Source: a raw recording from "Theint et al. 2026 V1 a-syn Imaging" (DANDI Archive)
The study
Alpha-synuclein aggregates form in cortical neurons in Lewy body dementias. The authors inject primary visual cortex (V1) of Thy1-jRGECO1a mice with alpha-synuclein pre-formed fibrils, which seed aggregates, or a control solution, then image the awake mice through a cranial window over the following months, at rest and during visual stimulation.

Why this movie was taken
It is one of many recordings, collected to compare neuronal activity between groups; it was not chosen for what it shows and may be uneventful. The mouse is awake and head-fixed before a black screen, 3 months after injection; its group (fibrils or control) is not given. Upper layers of V1 are filmed. jRGECO1a brightens when neurons fire; it does not report aggregates. Left: fluorescence, fixed contrast. Right: same field, dF/F against each pixel's 30th percentile in the clip, 0% black to +80% white, smoothed, dim pixels damped; faint flickering grain is photon noise. The clip is 59.6 s (150 frames, about 0.4 s each, 4 raw frames at 10 Hz averaged), cut from raw frames 947-1546 of 3000. Pixels are 1.1 µm. Frames are rigidly aligned; motion in depth and bleaching are uncorrected. No stimulus events are recorded.

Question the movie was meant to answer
Which V1 cells and processes are spontaneously active without a visual stimulus, when, and how strongly?

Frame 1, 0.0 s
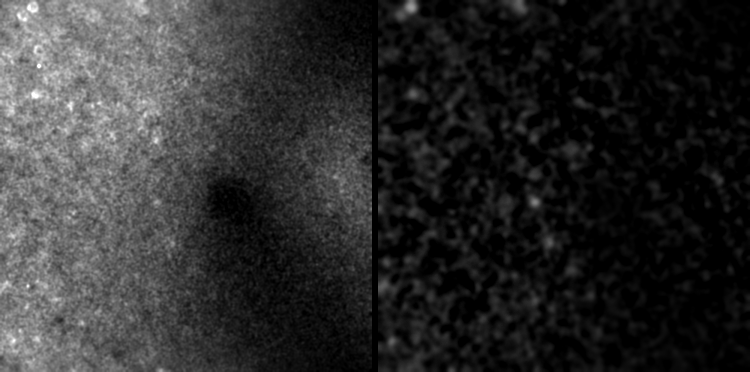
Upper-layer V1 is a dense felt of dendrites and axons with scattered pyramidal cell bodies, and at this instant most of it is near its resting calcium level. Thy1 drives jRGECO1a mainly in excitatory neurons. When one spikes, voltage-gated channels admit calcium, the sensor brightens within tens of milliseconds, and it fades over several hundred as calcium is cleared, so each averaged frame reports recent firing rather than single spikes. Without a visual stimulus, activity arises from recurrent cortical, thalamic and arousal-related input. The recording asks how much of this spontaneous firing occurs; elsewhere, alpha-synuclein aggregates have been linked to altered excitability and synapse loss, but this mouse's group is unknown.

A few neurons near the upper-left corner stand out as rings, because the sensor fills cytoplasm and is largely kept out of the nucleus. Much of the remaining glow is probably neuropil. One or more of these ringed cells is above baseline in dF/F, suggesting recent firing, and a small isolated spot near mid-field could be a process or a small part of a soma. The dim right side and dark patch are probably shadowed by overlying vessels, so silence there cannot be judged.

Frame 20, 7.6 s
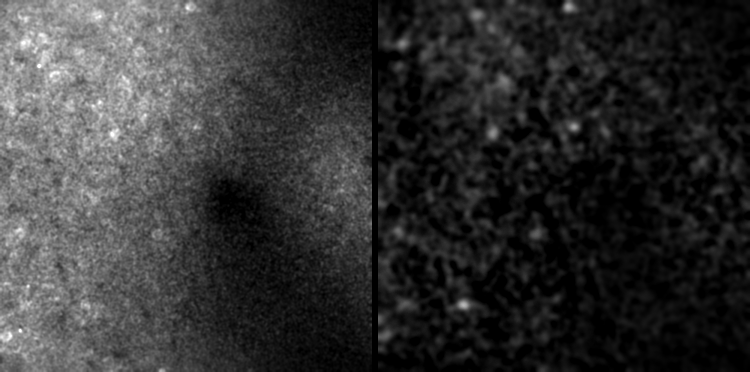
Individual pyramidal neurons are firing in brief, sparse bouts, with different cells taking turns rather than the network igniting together. Soma-sized calcium transients appear in one set of cells at 2.4 s. At 3.2 s a neuron in the brighter patch on the right reaches the +80% ceiling, falls to about half by 3.6 s and keeps fading in place, so firing on that side can be detected. A neuron near the upper-left cluster is strong at 4.0 s and again at 4.8 s, probably with two short bursts. One lower-left soma is raised at 5.2 s and stronger at 7.6 s, probably from renewed firing.

Scattered firing like this is common in upper-layer cortex, where inhibition holds most cells below threshold. At 6.8 s the signal falls about 10% across the whole field while one upper-left neuron stands out alone, probably from its own burst because a dimmer profile is still there at 7.2 s. By 7.6 s the neuropil has recovered, perhaps through shared input to dendrites and axons. New rings emerge while earlier ones fade, so a small focus shift could contribute.

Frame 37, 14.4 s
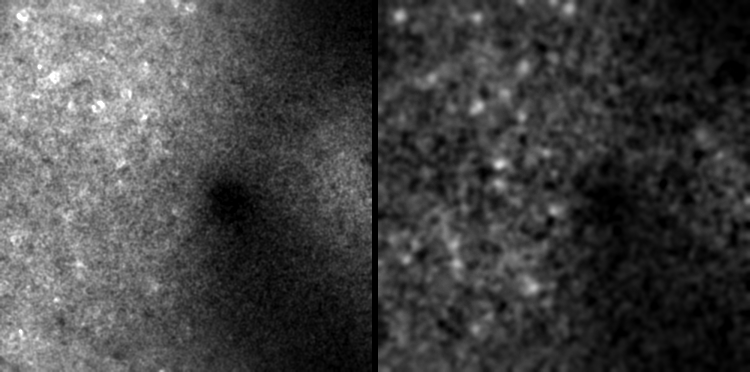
The network passes through a lull, a short diffuse rise, a hard joint burst in a few neurons and then a broader activation. At 8.8 s only scattered cells are modestly raised, and at 9.6-10.0 s both somata and neuropil sit at a low, suggesting that shared input has dropped. At 10.8 s the neuropil rises briefly across the field with few strong somata, probably as mostly subthreshold common input, and at 11.2 s one lower neuron fires as it wanes. An upper-left neuron is slightly raised at 12.0 s. By 13.2 s it and at least two others, plus one cut by the left edge, reach or exceed the +80% ceiling, probably from multi-spike bursts. Their signals drop to about half by 13.6 s, as calcium clearance would allow.

At 14.4 s a different, larger set of somata is moderately raised and fluorescence climbs about 15% across the field, suggesting common recurrent, thalamic or arousal-related drive. Several cells show sharper rings, so a shift in depth could account for part of this. The 13.2 s group also shows that some cells can be active together.

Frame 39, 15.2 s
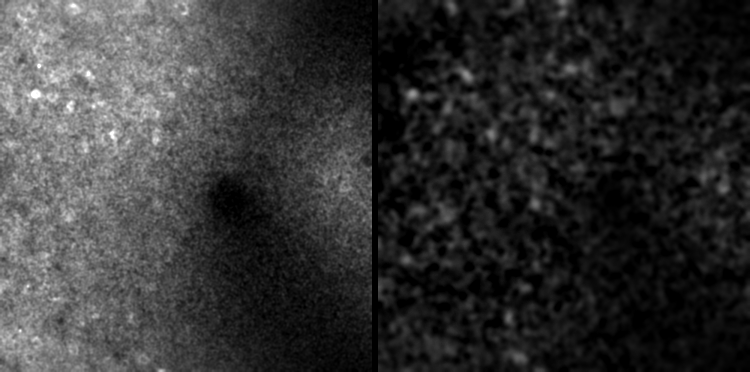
The shared activation ends quickly, and the neurons within it change from one moment to the next. At 14.8 s the neuropil is still raised across most of the field, but most of the mid-field somata active at 14.4 s have already weakened. One neuron at the top edge, near the upper-left cluster, now reaches the +80% ceiling, probably from a short burst, and is only slightly raised by 15.2 s. By then most somata are near baseline and the neuropil has lost more than half its rise, though a modest diffuse signal remains, consistent with waning common drive.

This speed is within reach of the sensor: in V1 neurons of Thy1-jRGECO1a lines the signal halves in 0.11-0.18 s (PMC6181368). A shift in depth probably contributes as well, because at 14.8 s small fixed bright points dim and several ringed cells of 14.4 s are replaced by others at different positions. That weakens the 14.4-14.8 s sequence as evidence for which cells took part. One compact left-side cell is bright at both 14.8 and 15.2 s but only modestly above its own baseline, so its brightness need not mean strong firing.

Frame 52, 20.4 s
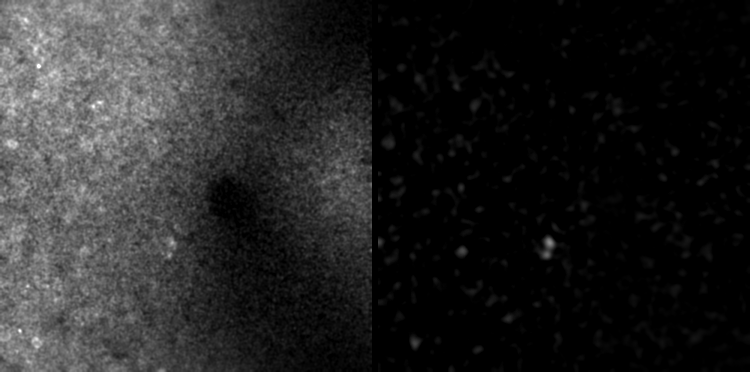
Sparse firing resumes as the shared neuropil signal subsides, with one brief diffuse rise on the way. A top-edge neuron rises at 16.0 s. At 16.4 s an upper-left corner neuron nears the ceiling, and an upper-left neighbour follows at 16.8 s. A soma below and left of the dark patch, raised since 16.4 s, is strongest at 17.6 s. At 18.0 s another upper-left neuron reaches the ceiling while the neuropil rises moderately on the left. It has halved by 18.4 s and fades stepwise with its ring still in view, as expected for a short spike burst followed by calcium clearance. Others take over at 18.8 and 19.6 s. The soma beside the patch is near baseline at 18.8 and 19.6 s, then rises again at 20.4 s, probably a second bout.

By 20.4 s the neuropil is at its lowest of the interval across nearly the whole field. Weaker common input is plausible, and a depth shift could add to it. A compact left-side cell dims by 16.0 s and a lower-left ring weakens after 18.4 s, so a few cells may also drift through focus.

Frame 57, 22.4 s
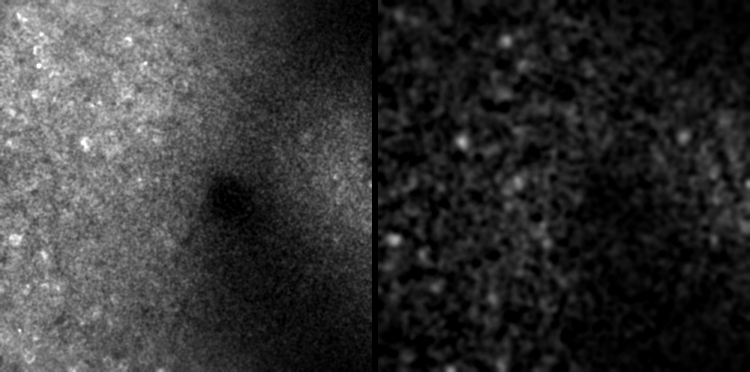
Firing passes quickly from cell to cell, then several neighbours become active together. The soma beside the dark patch fades over 20.8-21.2 s, consistent with calcium clearance. A lower-left neuron rises at 21.2 s, peaks at 21.6 s and is weak by 22.0 s, probably a short spike burst. Meanwhile an upper mid-field cell stays raised from 21.2 s, and at 22.0 s at least three other somata nearby are also clearly raised, perhaps through shared local input. One of these stays active at 22.4 s, suggesting a longer bout, while a left-edge soma seen at 20.8 s rises again.

The neuropil rises briefly at 20.8 s, then more broadly at 22.4 s, most strongly in the brighter patch on the right, where a soma-sized signal was already visible at 22.0 s. Common drive could explain this. The other upper mid-field cells are gone within the same 0.4 s step. The sensor decays fast enough for short bursts to end that quickly, but different rings sharpen at the same moment, so a depth shift could contribute.

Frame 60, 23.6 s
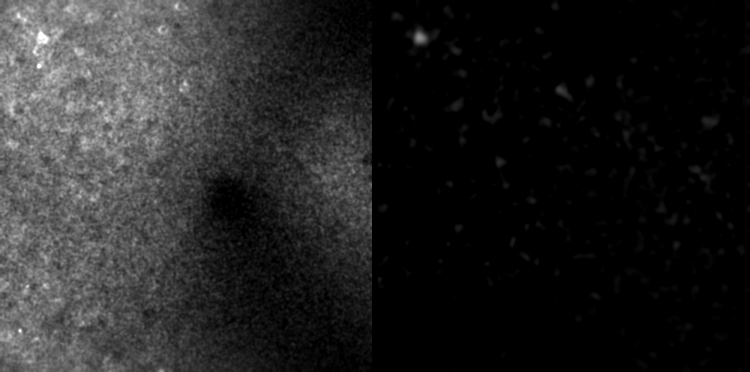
The shared signal subsides and then collapses, leaving one upper-left neuron as the only strongly active cell. While the neuropil is still raised at 22.8 s, the left-edge soma has already faded. A cell near the top edge strengthens at 22.8 s before weakening. A left mid-field neuron stays raised through 23.2 s, suggesting repeated spiking or a longer bout. In the upper-left cluster, the corner cell is strongest at 23.2 s and a neighbour takes over at 23.6 s, probably with its own short burst.

The neuropil eases by 23.2 s, mainly on the right, as waning common input would predict. By 23.6 s fluorescence is about 10% below its usual level across the whole field, and the left mid-field soma has all but disappeared. The sensor decays fast enough to follow such a withdrawal of activity, and small fixed bright points keep their brightness, which argues against a change in illumination or a large depth shift. The same upper-left neuron also stood alone in the field-wide dip at 6.8 s, so a small shift that favours this cell remains possible.

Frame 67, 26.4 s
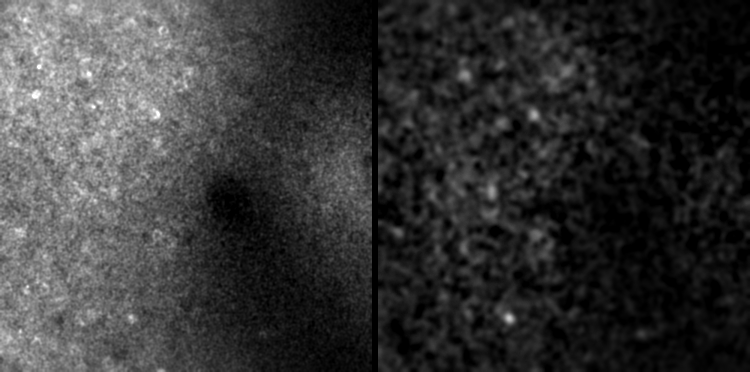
The population moves from near silence to a broad activation, with scattered firing in between. The upper-left neuron that was strong at 23.6 s is less than half as strong by 24.0 s and near baseline by 24.4 s, with a faint profile left in place, which fits calcium clearance after a burst. At 24.4 s the neuropil rises modestly and several mid-field and lower-left somata are raised. By 24.8 s most have faded, but a soma beside the dark patch persists and a cell in the upper-left corner strengthens, probably with its own burst. At 25.2 s a left mid-field neuron fires clearly in an otherwise quiet field, with a weaker partner nearby, and both are near baseline by 25.6 s.

The neuropil then rises at 26.0 s with few active somata, including in the brighter patch on the right. By 26.4 s it climbs further on the left, and at least four separate somata are raised. Diffuse signal leading somatic firing would fit shared input recruiting some cells to threshold, but sharper rings at 26.4 s leave a focus change possible. One compact, bright left-side cell shows little dF/F rise, so its brightness is not evidence of firing.

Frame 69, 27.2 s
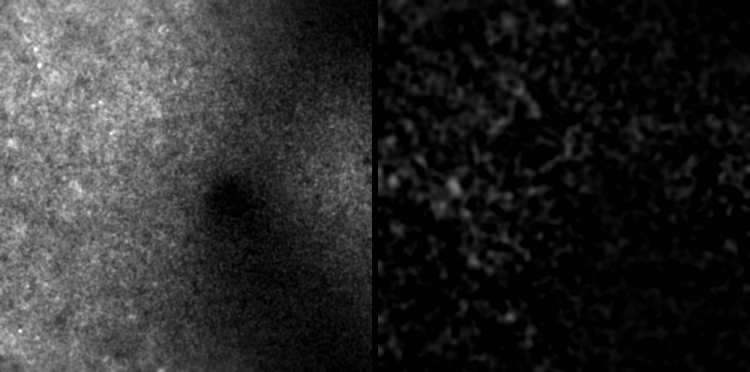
The broad activation winds down within about 0.8 s, and firing again narrows to a few cells. By 26.8 s the neuropil has eased and the upper-left soma is near baseline, while an upper mid-field soma is weakening. A left mid-field neuron remains clearly raised, suggesting continued spiking, and another soma below it rises. The lower-left neuron that was strongest at 26.4 s dims stepwise and is still faintly raised at 27.2 s, a pace that fits calcium clearance after a burst.

By 27.2 s the left mid-field neuron has faded away, while a different soma to its left becomes the clearest signal, perhaps with its own short bout. Waning common drive with fast clearance could explain these declines. Several rings and the compact left-side cell also dim in that step, so a small depth shift could contribute. Faint thread-like signals near mid-field might be dendrites, either weakly active or newly in focus, but they are too close to noise to call.

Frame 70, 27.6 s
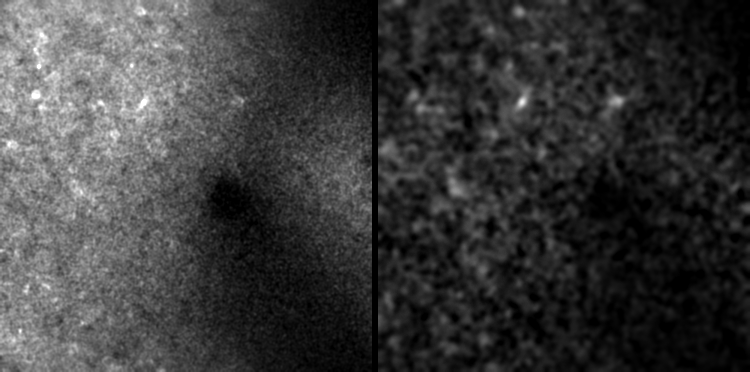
Diffuse activity returns across the left and upper tissue within one 0.4 s step, and two compact signals rise above it. The stronger, in the upper mid-field, is elongated and bright in raw fluorescence too. It may be a small slice through a soma or a thick dendrite carrying calcium from a short spike burst. An elongated profile with the same tilt lit up in the same place at 19.6 s, which suggests a structure that recurs rather than a chance one. A second, weaker signal appears above and slightly to the right of the dark patch, perhaps another neuron joining in. The left mid-field soma that led at 27.2 s remains raised, which fits clearance still under way or further spiking.

Renewed common input could explain the neuropil rise. The compact left-side cell also brightens, with only a modest dF/F change, and other bright profiles sharpen with it, so a small change in depth may contribute and could have helped bring the elongated structure into view. The thread-like mid-field signals do not clearly persist, so they remain weak evidence for active dendrites.

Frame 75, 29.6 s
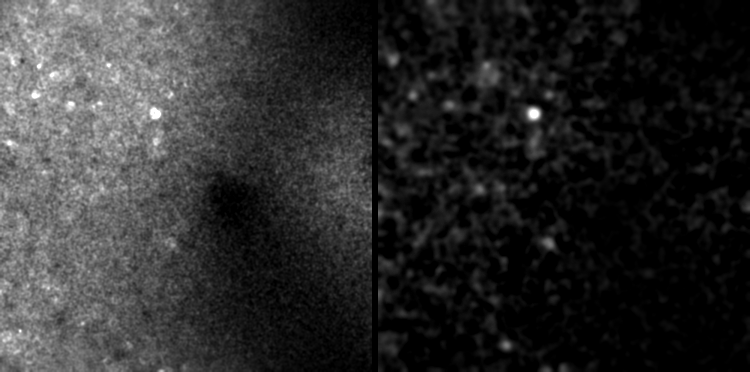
One upper mid-field neuron becomes strongly active by 28.0 s and stays at or near the +80% ceiling through 29.6 s, longer than most earlier transients. Repeated spiking probably keeps calcium entry ahead of clearance; a slight shrinkage of its signal at 29.6 s may mark the start of decline. A weaker, elongated signal just below it persists from 28.4 s and could be a proximal process or a neighbouring cell.

An upper-left neuron also nears the ceiling at 28.0-28.4 s, then fades by 28.8 s while its ring remains visible, so calcium clearance after a shorter burst is more likely than loss of focus. The neuropil rises at 28.0 s, then wanes unevenly to a low by 29.6 s, suggesting that the mid-field neuron's activity outlasts any common drive. A modest signal below the dark patch appears at 29.2-29.6 s.

The mid-field neuron was already active in this place at 26.4 s and its faint ring was in view at 26.8 s, so its abrupt rise is more likely real firing than arrival in focus. The elongated 27.6 s structure, about 20 µm away, vanishes as it begins.

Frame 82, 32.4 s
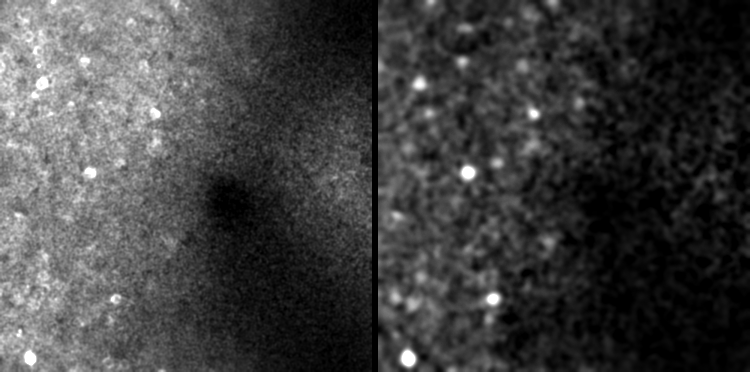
The local network goes from apparent quiet to progressive recruitment of separate neurons, ending in a broad activation. At 30.0 s the long-active upper mid-field neuron has weakened to little more than half, and by 30.4 s only a faint profile is left in place. Fluorescence falls about 11% across the whole field in the same step. The neuron's stepwise fade, while fixed bright points hold their brightness, fits the end of its bout and calcium clearance better than a large depth shift, though a small one is not excluded.

By 31.2 s the neuropil is back and a lower-left soma is strongly raised. It stays so through 32.4 s, probably from repeated spiking. An upper-left neuron joins at 31.6 s, and one near the lower-left corner reaches the ceiling at 32.0 s. A left mid-field neuron is moderate then and saturates by 32.4 s. The lower-left soma's ring holds steady, which favours real firing in these cells.

At 32.4 s the left-side neuropil jumps and the upper mid-field neuron reappears, perhaps through shared recurrent or arousal-related drive, although additional profiles sharpen too, so refocusing may contribute.

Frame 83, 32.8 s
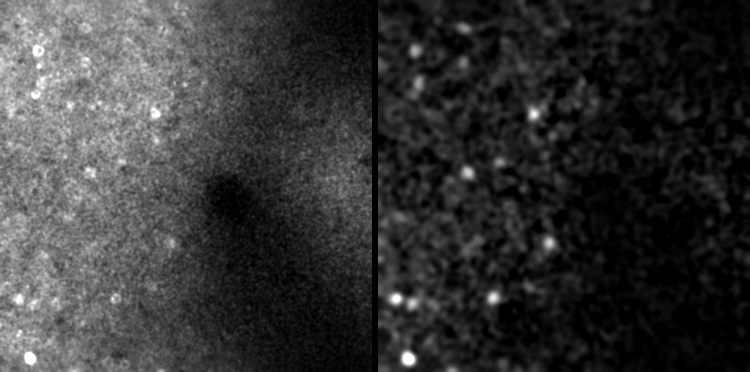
The broad activation breaks up within one 0.4 s step, as the neuropil falls over most of the field while individual neurons stay active or newly join. The neuron near the lower-left corner remains at the ceiling, so it is probably still spiking. The left mid-field neuron drops from saturation to a moderate level and the lower-left soma dims with its ring still visible, both compatible with calcium clearance after bursts. The upper mid-field neuron declines only slightly. Meanwhile a soma below and left of the dark patch strengthens from a faint rise at 32.4 s, and two neighbours near the lower-left edge brighten, perhaps recruited late by the shared drive.

Loss of common input could explain the neuropil drop, but in the upper-left cluster the bright cell of 32.4 s gives way to sharper rings at other positions. A depth shift therefore probably contributes, making the onsets and declines in that cluster least certain.

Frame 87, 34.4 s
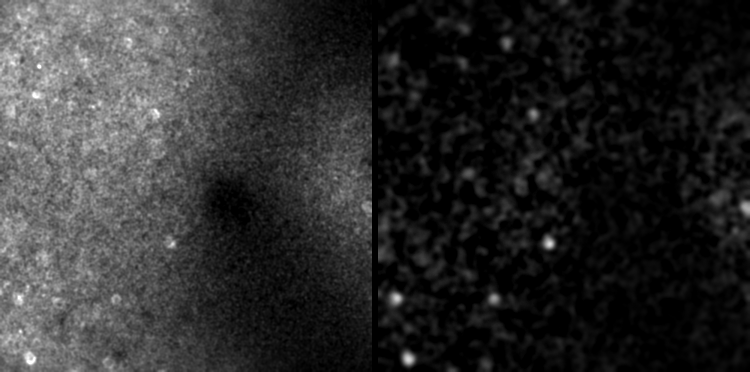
The activity left over from the 32.4 s activation narrows to a few neurons, and several of them pause and resume together. The soma below and left of the dark patch strengthens through 33.6 s and, after a dip at 34.0 s, is still strong at 34.4 s, so it is probably spiking repeatedly. A top-edge neuron jumps at 33.2 s, nears the ceiling at 33.6 s and has weakened by 34.0 s. An upper-left cell rises abruptly at 33.6 s and is faint by 34.4 s, which fits a short burst and calcium clearance. The left mid-field neuron keeps fading, supporting the earlier clearance reading.

The lower-left corner, left-edge and upper mid-field neurons weaken sharply at 33.6-34.0 s, then strengthen in the same places at 34.4 s. The corner neuron's dim ring stays in view between its two bright periods, and the mid-field ring is faintly visible too. A shared pause and re-firing is therefore likelier than loss of focus, although a small depth excursion could add to it. The neuropil does not follow them: it is raised at 34.0 s and falls at 34.4 s. A right-edge soma brightens from 34.0 s, perhaps newly active.

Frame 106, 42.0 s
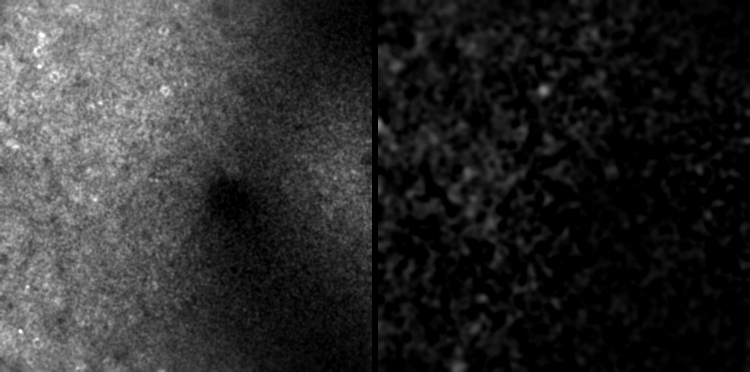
The resumed lower-left activity dies away, and the network returns to sparse firing in which a few left-side neurons burst repeatedly. At 34.8-35.2 s the left-edge neuron reaches the ceiling, probably from continued spiking. By 35.6 s it, the soma below and left of the dark patch and the right-edge soma have weakened, which fits calcium clearance, while a mid-field soma left of the patch leads. At 36.8 s one upper-left neuron nears the ceiling as the whole field sits about 10% below its usual level. It halves by 37.2 s although the field stays low, as clearance after a burst would predict.

At 38.8 s two other neurons become the strongest, one in the upper left and one at the left edge. Both fade over 39.2-39.6 s and fire again at 40.4 and 40.8 s respectively, probably second bouts. The first upper-left neuron is also strong again at 40.8 s, before the field dips at 41.2 s, then fades in place. That timing favours real firing, though small depth shifts may still contribute. The neuropil recovers on the left and upper side at 41.6-42.0 s with little somatic activity, perhaps from subthreshold or dendritic input.

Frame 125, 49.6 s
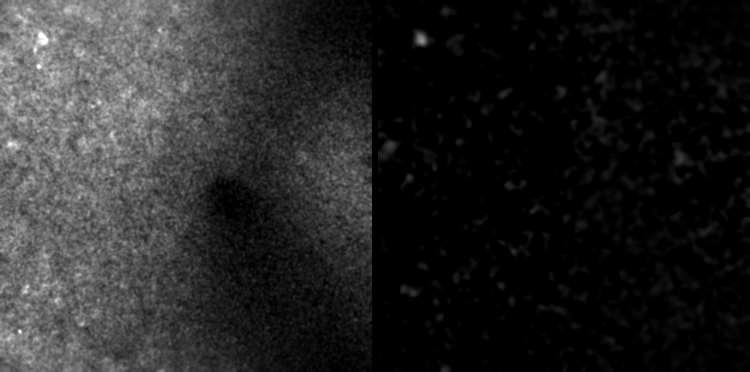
The network falls briefly quiet, then small, changing sets of neurons fire until a modest broad rise, followed by another collapse. At 42.4 s an upper-left neuron is strongly raised, and by 43.2 s almost no soma stands out. An upper-left-of-centre neuron leads at 44.4 s, and a lower neuron nears the ceiling at 44.8 s. A clear ring in the brighter patch on the right stays raised from 44.8 to 46.4 s, long enough to suggest repeated spiking, and at 45.6 s a lower-left and a bottom-edge soma are strong with it. The neuropil rises modestly at 46.4-46.8 s. At 47.2 s, just after that rise, one lower-left neuron nears the ceiling. By 48.4 s it has faded, while a close neighbour and a left-edge soma are raised.

At 49.2-49.6 s the left-side tissue falls to its baseline while the right stays faintly raised, and many rings dim. One upper-left neuron stands out alone, much as at 6.8, 23.6 and 36.8 s. Fixed bright points keep their brightness, so a large depth shift is unlikely. The recurring pairing could mean that this neuron fires when its neighbours withdraw, or that a small shift favours it.

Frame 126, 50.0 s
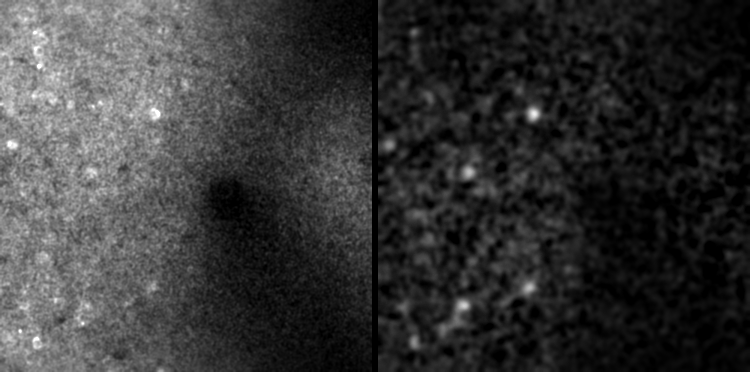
Several separate neurons are firing as shared activity returns after the drop at 49.6 s. Within one 0.4 s step, diffuse signal rises across the left and middle tissue and many ringed somata stand out again, while the upper-left neuron that stood alone fades to near baseline. With the fast decay of this sensor, a burst that had ended could fade that far in 0.4 s.

The increase is selective. An upper mid-field soma is strongest, and it is the same neuron that held the long bout at 28.0-29.6 s. A left mid-field soma, the one that saturated at 32.4 s, and two lower neurons are also clearly raised, whereas other visible rings, and the bright compact left-edge cell, show little or modest dF/F. The strongest cells therefore probably contain extra calcium from recent spikes, perhaps through shared input. A small return in depth could sharpen some rings and add to the diffuse rise, and one frame cannot show whether these signals decay like transients.

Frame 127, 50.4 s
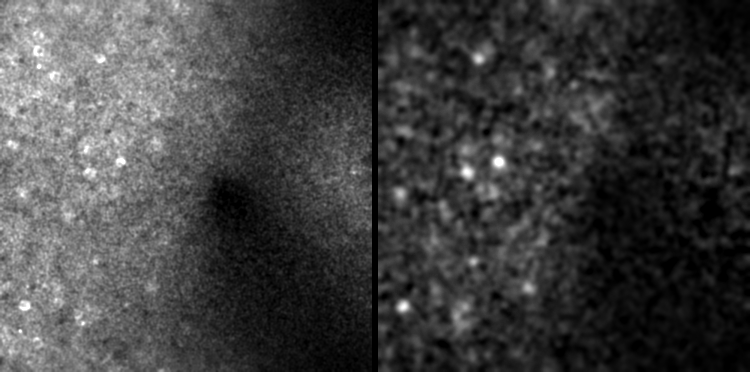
The activation spreads, with raised calcium in the neuropil over most of the left and upper tissue, and a partly different set of neurons leading. The left mid-field soma already raised at 50.0 s strengthens in place, so it is probably still spiking. A close neighbour, about 35 µm away, reaches the ceiling within the same 0.4 s step, and weaker signals appear around the pair, as local recurrent excitation or shared input might produce. The same two neurons were also active together at 32.4 s. An upper-left neuron and a lower-left ringed soma also become strong.

Of the two lower neurons raised at 50.0 s, the one below the dark patch eases slightly but stays visible, consistent with clearance or weaker spiking. The upper mid-field soma that led at 50.0 s drops to a faint ring in the same place. The sensor decays fast enough for a short burst to end this way, so a further depth shift is not needed, though other rings sharpen and a small one could contribute. The new onsets remain provisional until they can be followed in place.

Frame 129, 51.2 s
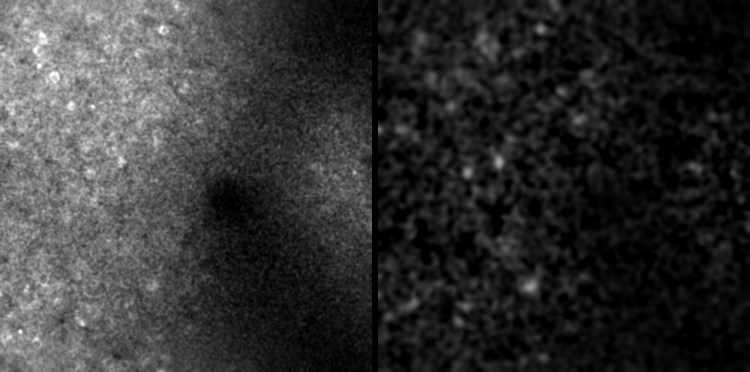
Two neighbouring left mid-field neurons carry the activation to its peak, even as the shared signal recedes. Both are at the ceiling by 50.8 s, in the same places as at 50.4 s, while the neuropil eases. This supports real spiking in the pair, perhaps through common local excitation, and makes their 50.4 s rise less provisional. The lower-left soma weakens by 50.8 s with its ring still visible, as clearance after a burst would predict.

A different upper-left neuron is strong only at 50.8 s. Its ring is visible before, during and after, so a short burst is likelier than refocusing.

By 51.2 s the pair drops together to about half, an amount calcium clearance alone could produce, and the neuropil falls broadly. The lower-left ring is lost while a top-edge ring sharpens, so a small depth shift could contribute. The lower soma below the dark patch, raised at 50.0-50.4 s and faint at 50.8 s, is now among the clearest signals, possibly firing again.

